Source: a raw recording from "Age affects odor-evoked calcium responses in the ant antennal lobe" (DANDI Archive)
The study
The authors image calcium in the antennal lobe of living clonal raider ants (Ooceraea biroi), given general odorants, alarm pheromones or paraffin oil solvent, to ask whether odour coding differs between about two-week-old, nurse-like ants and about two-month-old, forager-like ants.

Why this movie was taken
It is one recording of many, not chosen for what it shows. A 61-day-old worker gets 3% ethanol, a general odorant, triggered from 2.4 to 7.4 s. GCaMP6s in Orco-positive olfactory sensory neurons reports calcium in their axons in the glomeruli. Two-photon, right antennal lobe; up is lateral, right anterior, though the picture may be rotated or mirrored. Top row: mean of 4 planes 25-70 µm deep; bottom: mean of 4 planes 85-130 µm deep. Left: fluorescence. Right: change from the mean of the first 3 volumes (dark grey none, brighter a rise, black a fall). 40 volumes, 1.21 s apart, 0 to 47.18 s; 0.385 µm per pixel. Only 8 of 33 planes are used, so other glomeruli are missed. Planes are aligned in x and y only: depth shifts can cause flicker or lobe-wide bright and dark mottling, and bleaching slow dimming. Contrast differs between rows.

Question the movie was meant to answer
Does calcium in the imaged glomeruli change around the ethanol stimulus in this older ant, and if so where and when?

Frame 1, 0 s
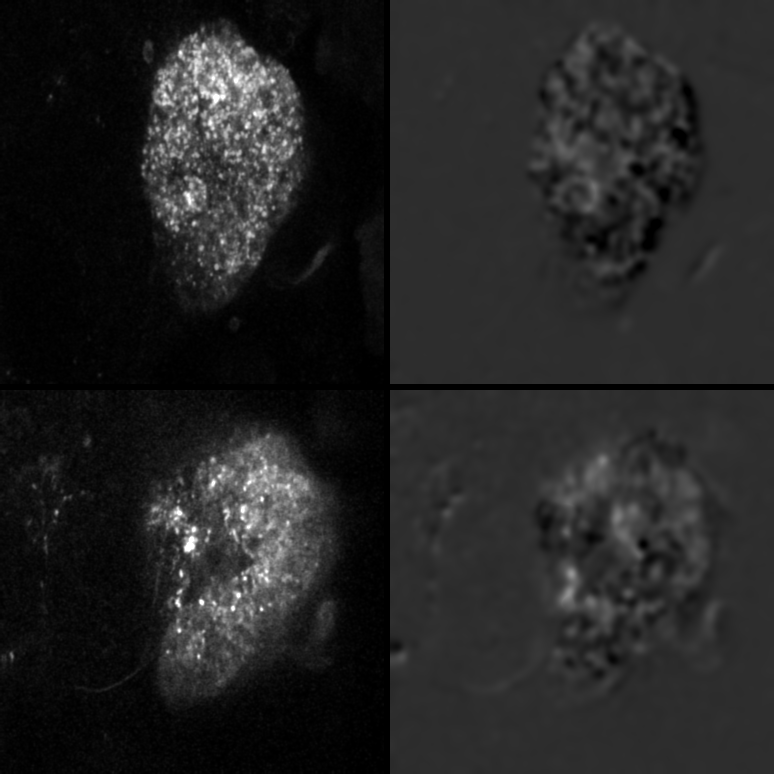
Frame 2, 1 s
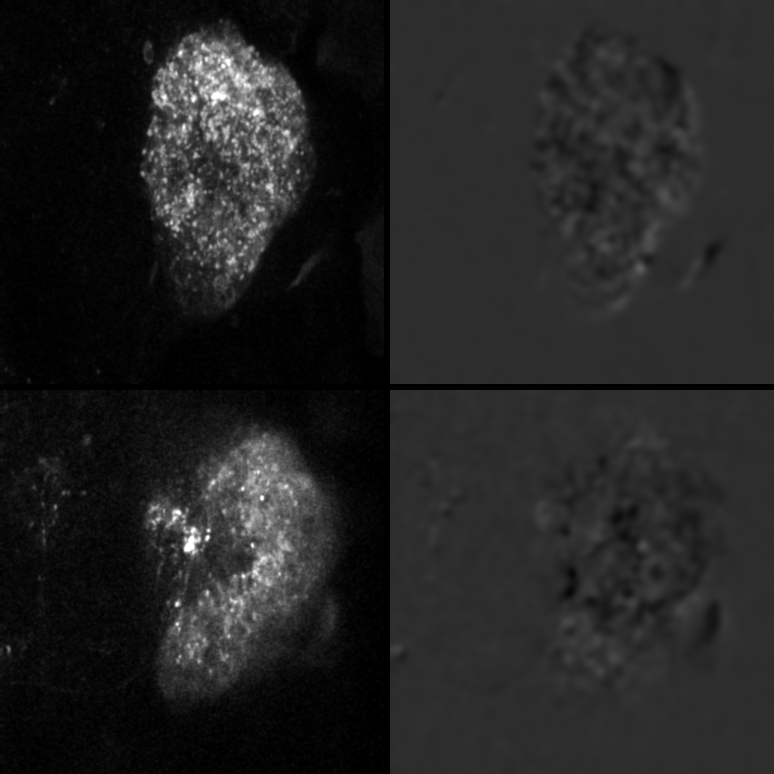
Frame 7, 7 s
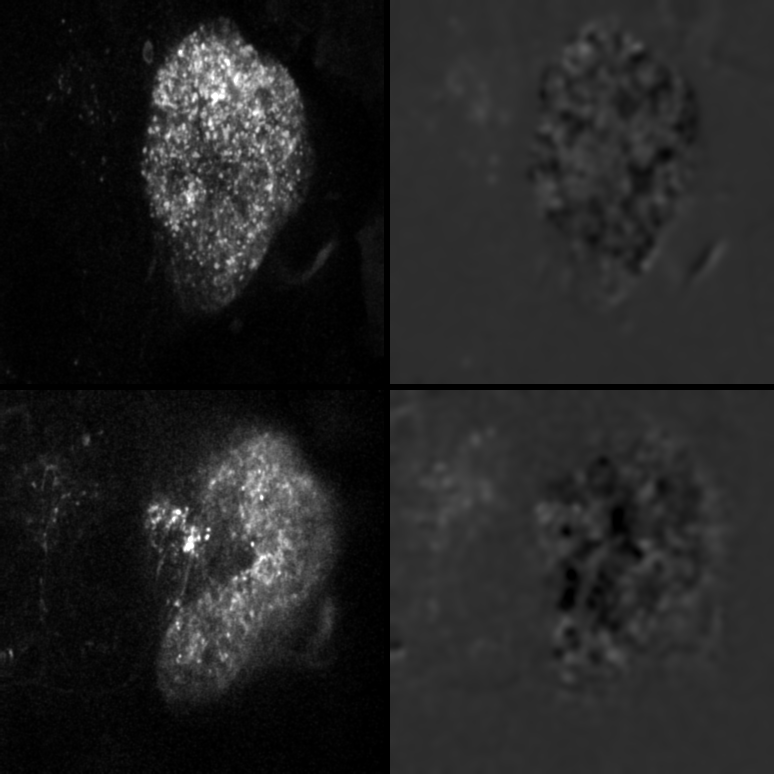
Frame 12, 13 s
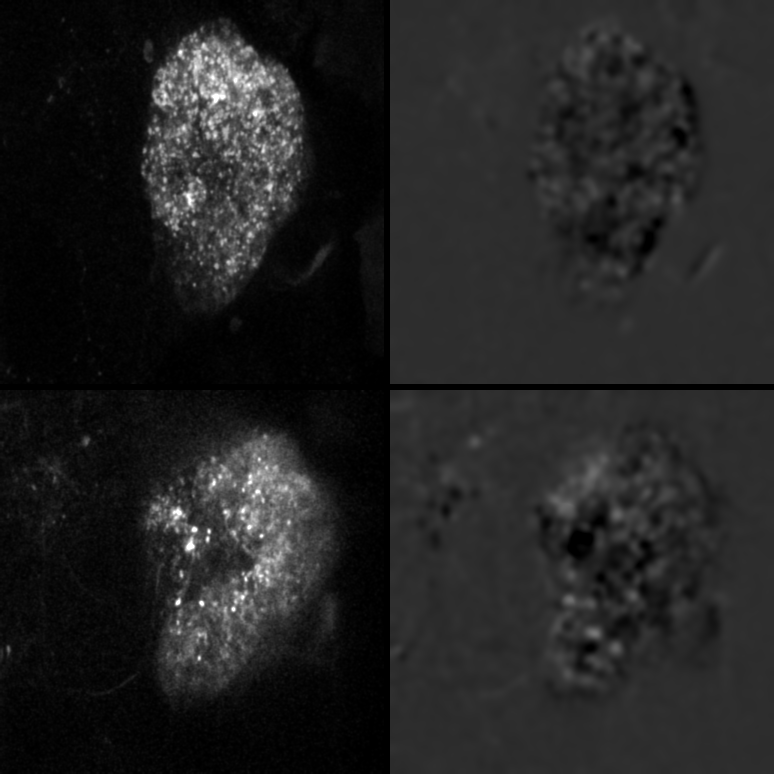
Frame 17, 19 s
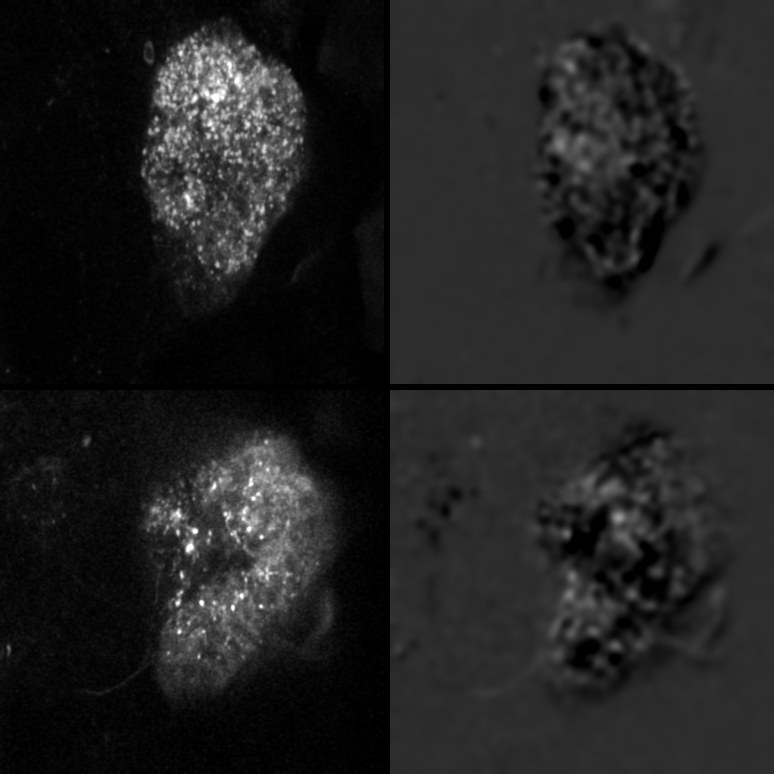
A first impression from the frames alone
Labelled neurites outside the lobe, not the imaged glomeruli, carry the odour-timed calcium rise. Seen: the arbor shows no rise at 2 s. It brightens at 4 s, peaks near 5 s and fades by about 12 s, while the lobe nearly holds its position. The rise appears in both depth ranges. Established: Orco-positive sensory axons are expected to end mainly in antennal lobe glomeruli. Inference: a second set of labelled neurites is recruited by the stimulus. They could be sensory axons that bypass the lobe (for example toward the suboesophageal zone), mechanosensory or contact-chemosensory axons with off-target reporter, or central neurons. The decline starts before odour offset, which suggests adaptation or an onset response. One ethanol trial cannot separate odour from airflow or solvent.

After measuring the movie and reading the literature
Nerve fibres outside the smell centre brighten
When ethanol vapour was released to one ant, sparse beaded nerve fibres beside its smell centre brightened for several seconds in both of two trials, but without a blank-air trial, and with such fibres in other ants also lighting up later, we cannot say whether smell, the puff of air or general arousal caused it.

No solvent, air-only or no-valve trial was offered, so what drives this signal is untested. What is seen: in one ant, in 2 of 2 ethanol trials, a sparse beaded arbor beside the antennal lobe brightens around the stimulus.

In the main movie the deep arbor goes from -5 % at frame 3 to +37 % and +64 % at frames 4 and 5 and is back at baseline by frame 12; the superficial signal peaks at +83 % at frame 6 and decays until about frame 16. The first step is 37 %, against a later frame-to-frame SD of 2.3 %. The lobe stays similar to its baseline (0.96-0.98), and when it later drifts most in depth the arbor is dimmer, not brighter. The second ethanol trial starts at the same frame and has the same spatial map (r = 0.75; 12 of 12 late-drift nulls at 0.13 or less).

Some measurements go against a clean story. Off-brain light rises in the superficial planes. A soma-like body beside the arbor brightens and stays bright, so there is some local depth motion. The second trial has a lobe shift at onset, though it persists while the arbor fades. Averaging 4 planes 15 um apart could bring an unseen arbor into view; I hold this unlikely, not excluded.

Across all six movies, the largest off-lobe step falls at frame 4 or 5 in at least one depth range in 5 of 6, including hexanone and ethylpyrazine. That speaks for a link to the valve, but not for ethanol. The hexanone response in the same ant is weak (+15 % superficial, +7 % deep) although hexanone drives a lobe glomerulus. Of two other ants given ethanol, one is time-locked but has a later, second bout, and the other responds only from 8.5 s.

A second labelled set of neurites active around the stimulus is therefore supported; Orco axons bypassing the lobe are not shown. Their sparse form, nearby soma-like bodies and late bouts in other ants fit off-target central neurons better (inference). 'Not the imaged glomeruli' covers only 8 of 33 planes, and the early decline as adaptation is not reproduced.

The parts of the paper I read analyse only regions inside the lobe; its figures and the line's original description could not be seen. The nearest paper opened shows odour-evoked calcium beyond the lobe in honey bees; spurious central label is known in an orco-QF2 mosquito line, and Orco axons outside the lobe in another mosquito. Left as new is only this unidentified arbor in this ant line. A paraffin-oil trial from the same ant, with all planes, would decide most of what remains open.

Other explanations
1. Orco-positive sensory axons that bypass the lobe (antennal, or mouthpart axons to the suboesophageal zone), about 12 %. FOR: the driver is Orco, and Orco-positive SEZ axons are known in mosquitoes. AGAINST: sparse, not glomerular, on the posterior side of the lobe in a brain opened over the lobe, and late bouts in other ants. Orientation not certain, so not excluded.
2. Off-target mechanosensory axons reporting the valve or airflow, about 13 %. FOR: frame 4-5 steps with three different odours in 5 of 6 movies; stimulus air is rerouted through a vial at that time. AGAINST: hexanone through the same system in the same ant gave only +15 % superficial and +7 % deep, at a somewhat different view. No air-only trial to decide.
3. Spontaneous or movement-related bouts not driven by the stimulus, about 8 %. FOR: late bouts in 16038091 and 16043899. AGAINST: 2 of 2 ethanol trials in this ant start in the same frame; 5 of 6 movies step at frame 4-5.
4. Depth shift, projection or other artefact, about 7 %. Each row averages 4 fixed planes 15 um apart, aligned only in x and y, so an arbor lying between planes could move into view. FOR: in 16034428 the lobe shifted at onset (similarity 0.96 to 0.83), and its bead pattern changed (baseline-to-response r only 0.25 deep, 0.38 superficial); soma-like and ring landmarks moved in the main movie. AGAINST: main-movie lobe 0.96-0.98 at the rise, large later drift gives no rise, and the shift in 16034428 persists while the arbor fades.

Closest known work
NEAREST, opened: PMC9917304, honey bees with pan-neuronal GCaMP6f: odour responses in antennal lobe, lateral horn and mushroom body, a rise then a long undershoot. Same: hymenopteran, odour-evoked calcium outside the lobe, later undershoot. Differs: broad expression, air controls. Left as new: only that a sparse unidentified off-lobe arbor in this Orco-QF2 ant line changes around the stimulus.
PMC11917485 (opened): Aedes orco-T2A-QF2 with QUAS shows spurious central-brain label attributed to 3xP3 markers; marker-free lines label lobe and SEZ. Same: Orco/QF2/QUAS with off-target central label. Differs: mosquito, putative glia among the labelled cells, marker here is ie1-DsRed, no off-target activity measured.
PMC5063964 (opened): Anopheles Orco-QF2 axons from labella reach the SEZ. Same: Orco axons outside the lobe. Differs: glomerular SEZ target, no activity imaging.
PMC2603598 (abstract only): Drosophila mushroom body calcium responses to airflow; supports an airflow cause.
PMC13733831 (opened, abstract-length text only): GCaMP6s in clonal raider ant pupal OSNs, spontaneous activity; no off-lobe neurites in the text shown.

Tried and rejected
Bleaching, x-y drift, repeated frames and display scaling as the cause of the main-movie rise: rejected; depth shift made unlikely, not excluded. Early decline as adaptation: not reproduced; in 16034428 the deep region holds about +60 % to frame 8 and the main-movie superficial haze holds +82 % at frame 7. Superficial onset one volume after deep as a biological delay: planes within one 1.21 s volume are scanned at different times, so it can be sampling. Bead masks chosen by transients at any time inflate amplitudes, so only their timing is used. Subtracting the off-brain control inflates percentages, so only the step times are used. Ethanol-versus-hexanone map correlation of 0.14-0.15 does not show odour-specific cells, since the view differs. The first spatial null was contaminated and replaced in a check.

